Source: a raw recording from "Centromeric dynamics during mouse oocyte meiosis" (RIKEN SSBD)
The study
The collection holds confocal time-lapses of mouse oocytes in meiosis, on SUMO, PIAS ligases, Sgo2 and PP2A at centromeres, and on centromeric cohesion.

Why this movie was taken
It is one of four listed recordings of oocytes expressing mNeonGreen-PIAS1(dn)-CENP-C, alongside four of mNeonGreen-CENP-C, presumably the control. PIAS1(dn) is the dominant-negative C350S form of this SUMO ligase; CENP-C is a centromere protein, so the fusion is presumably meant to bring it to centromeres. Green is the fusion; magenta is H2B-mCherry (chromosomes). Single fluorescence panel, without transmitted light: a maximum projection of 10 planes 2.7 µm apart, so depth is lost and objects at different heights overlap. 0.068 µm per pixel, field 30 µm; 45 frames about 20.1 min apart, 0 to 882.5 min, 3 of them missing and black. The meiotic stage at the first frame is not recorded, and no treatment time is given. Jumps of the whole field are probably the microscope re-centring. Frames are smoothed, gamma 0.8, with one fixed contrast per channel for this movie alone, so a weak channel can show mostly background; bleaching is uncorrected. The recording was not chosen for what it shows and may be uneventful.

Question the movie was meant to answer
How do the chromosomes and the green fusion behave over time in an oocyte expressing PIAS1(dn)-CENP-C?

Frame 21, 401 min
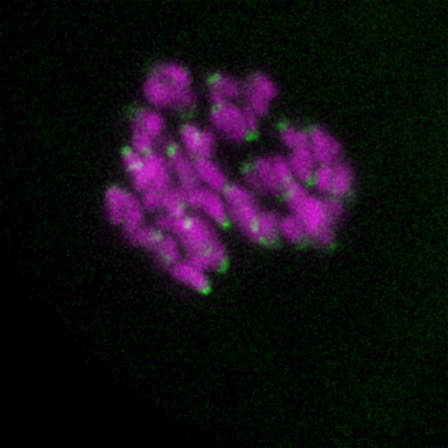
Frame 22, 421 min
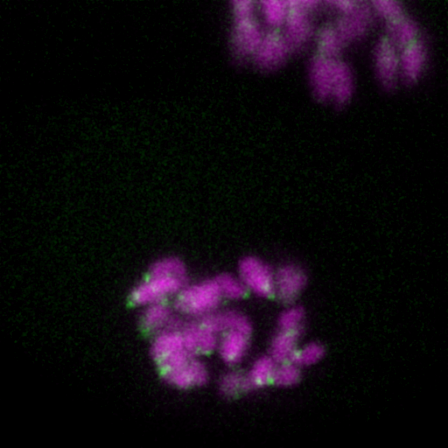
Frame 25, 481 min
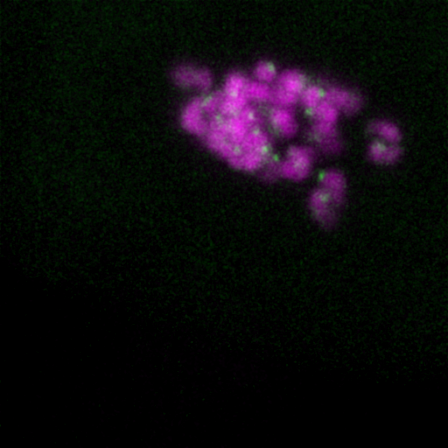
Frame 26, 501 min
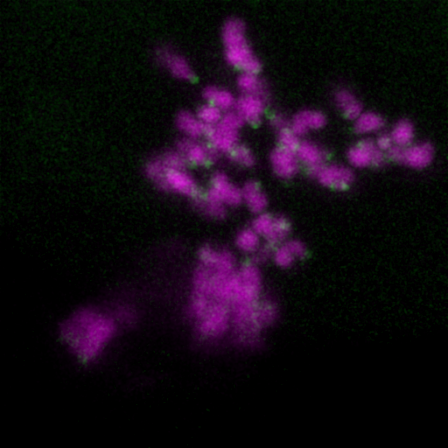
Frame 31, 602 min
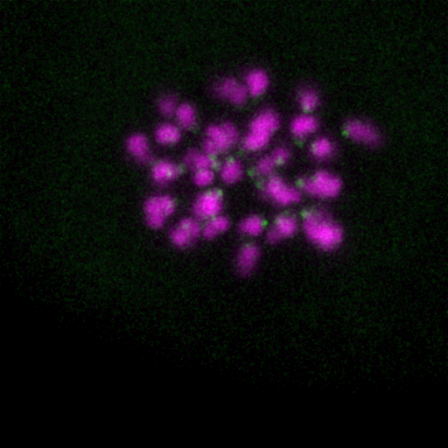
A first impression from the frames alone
Probable polar-body chromatin forms a hollow shell, then resolves into separate chromosomes. Seen: at 441 min this set is a broad disc of resolved strands; at 461 min its H2B lines a hollow, cropped shell about 10-12 µm across; at 501 min two masses are joined by faint diffuse H2B, at 521 min a curved band links masses among small separate bodies, and at 542 min discrete bodies are present, one with a terminal fusion focus. The diffuse haze and curved band could be remnants of the shell, giving more continuity than the notes used, although the set was out of view at 481 min. Inference: it may briefly have formed a nucleus-like compartment and recondensed in step with the egg's meiosis II entry. Polar-body chromatin is often assumed to degenerate passively.

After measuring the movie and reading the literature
Polar body chromosomes briefly surround a nucleus-like compartment
In one of six mouse eggs filmed, about an hour after the first division, the chromosomes in the small discarded cell lay around a smooth round compartment holding faint histone signal; separate chromosome-like bodies were seen there about 60-80 minutes later, but no marker shows whether the compartment was a true nucleus.

What is missing comes first: no lamin, import or membrane marker, no single planes, and no view of this set at 481 min. The compartment is clear in one frame of one movie out of six.

After the first meiotic division a mouse egg goes straight into meiosis II without rebuilding a nucleus. Did the sister set, in the first polar body, briefly do so here?

The frame itself is real. At 441 min the polar-body set is a disc of resolved strands; at 461 min it lies around a smooth round compartment about 12-13 µm across. Dense chromatin forms caps on two sides, so 'shell' overstates it. The interior carries a flat histone haze that ends sharply at the rim. At 40-50 pixels from dense chromatin the signal averages 5.0, against 0.7-0.9 for the same set in the two preceding frames and 0.3-2.5 in three other movies; a fourth, L18, has too high a background for the test. Glow therefore does not explain it.

Whether the rim is a nuclear edge is less sure. Green cytoplasm continues outside it in 4 of 11 sectors, but not clearly on the right or toward the egg, where the rim may meet the cell surface. The fusion is not enriched inside, so this channel gives no sign of import.

The sequel is weaker still. At 501 min two masses flank a hazy zone, but the distance-matched haze is then no more than glow. Small bodies and a curved band follow at 521 min, and separate bodies at 542 min, two with clear green foci. Return to individual chromosomes is the simplest reading; fragmentation is not excluded. Measured histone falls to about a third between 441 and 461 min, so maximum projection of too few planes could have produced the hollow by showing one slice of a closed body.

The other movies do not settle it. Polar bodies leave the field in L14 and L22, L24 shows no anaphase in the frames sampled, and controls L3 and L18 give cropped or interrupted views without a compartment.

I put a nucleus-like compartment at about 52%, degeneration at 20%, chromatin at the surface or a vacuole at 18%; nucleus formation followed by true recondensation gets 28%. Cause is untested. The record says nothing and the source paper was not found. The nearest opened paper, PMC4418673, reports nuclei after meiosis I in eggs given inhibitors. What would be new is a brief version in the polar body alone, and that needs a lamin or import reporter at 3-5 min intervals.

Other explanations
1. Early degeneration (about 20%): chromatin marginated into caps, then fragmented. For: crescent caps, scattered bodies, loss of measured H2B. Against: bodies of chromosome size, two with a clear centromere-fusion focus at 542 min. Not excluded; it may itself involve a nuclear envelope.
2. Chromatin against the polar-body surface, or around a vacuole, with histone in the cytoplasm or lumen (about 18%). For: in the right-facing and egg-facing sectors no clear green cytoplasm lies beyond the rim, and green inside equals ordinary polar-body cytoplasm. Against: green continues outside in 4 of 11 sectors, and the polar-body cytoplasm beyond the rim there is nearly free of H2B (0.4-1.1).
3. Projection, glow or focus artefact (about 7%). Glow is excluded by the plateau and the distance-matched test. Missing planes could explain the hollow and the H2B loss, but not the haze or its sharp edge.
4. The later bodies come from the egg set (about 3%). They lie in or over the dark zone beyond the egg edge, overlapping it in projection; the gap at 481 min leaves this open.

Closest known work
Nearest, PMC4418673 (opened by keyword): nicotinamide, or flavopiridol given in late meiosis I, makes mouse oocytes extrude a polar body and then form a nucleus with decondensed chromatin in place of metaphase II; it cites similar behaviour in Mastl- and Emi2-deficient oocytes and shows a first polar body dividing after flavopiridol at metaphase II. Same: an interphase-like nucleus after meiosis I. Differs: there it is in the egg and under inhibitors. Left as new: a possible brief case in the polar body while the egg goes on to meiosis II, in one oocyte.
PMC3256179 (opened by keyword) and PMC2746308 (opened by keyword): polar-body size and ectopic polar bodies; no first-polar-body nucleus in the passages shown.
PMC8629431 (opened by keyword): meiosis I-to-II chromosome state; none in the passages shown.
PMC3690527 (not opened, abstract only): polar-body protrusion.

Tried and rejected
A whole-frame count of hazy pixels was uninformative, because background rises and differs between movies. Haze inside the chromosome hull relative to chromosome brightness failed as a discriminator: frame 24 scores 0.048, but the same set at 421 min scores 0.038 and L18 0.056-0.061; it mixes near glow and background, so the distance-matched test replaced it. The first green measurement covered only two broad regions and suggested cytoplasm all round; the sector version narrowed that to 4 of 11 sectors. Green-focus counts are noise-limited, so no chromosome count is claimed. Ten literature searches returned no report of a first-polar-body nucleus, but the index covers titles and abstracts only.

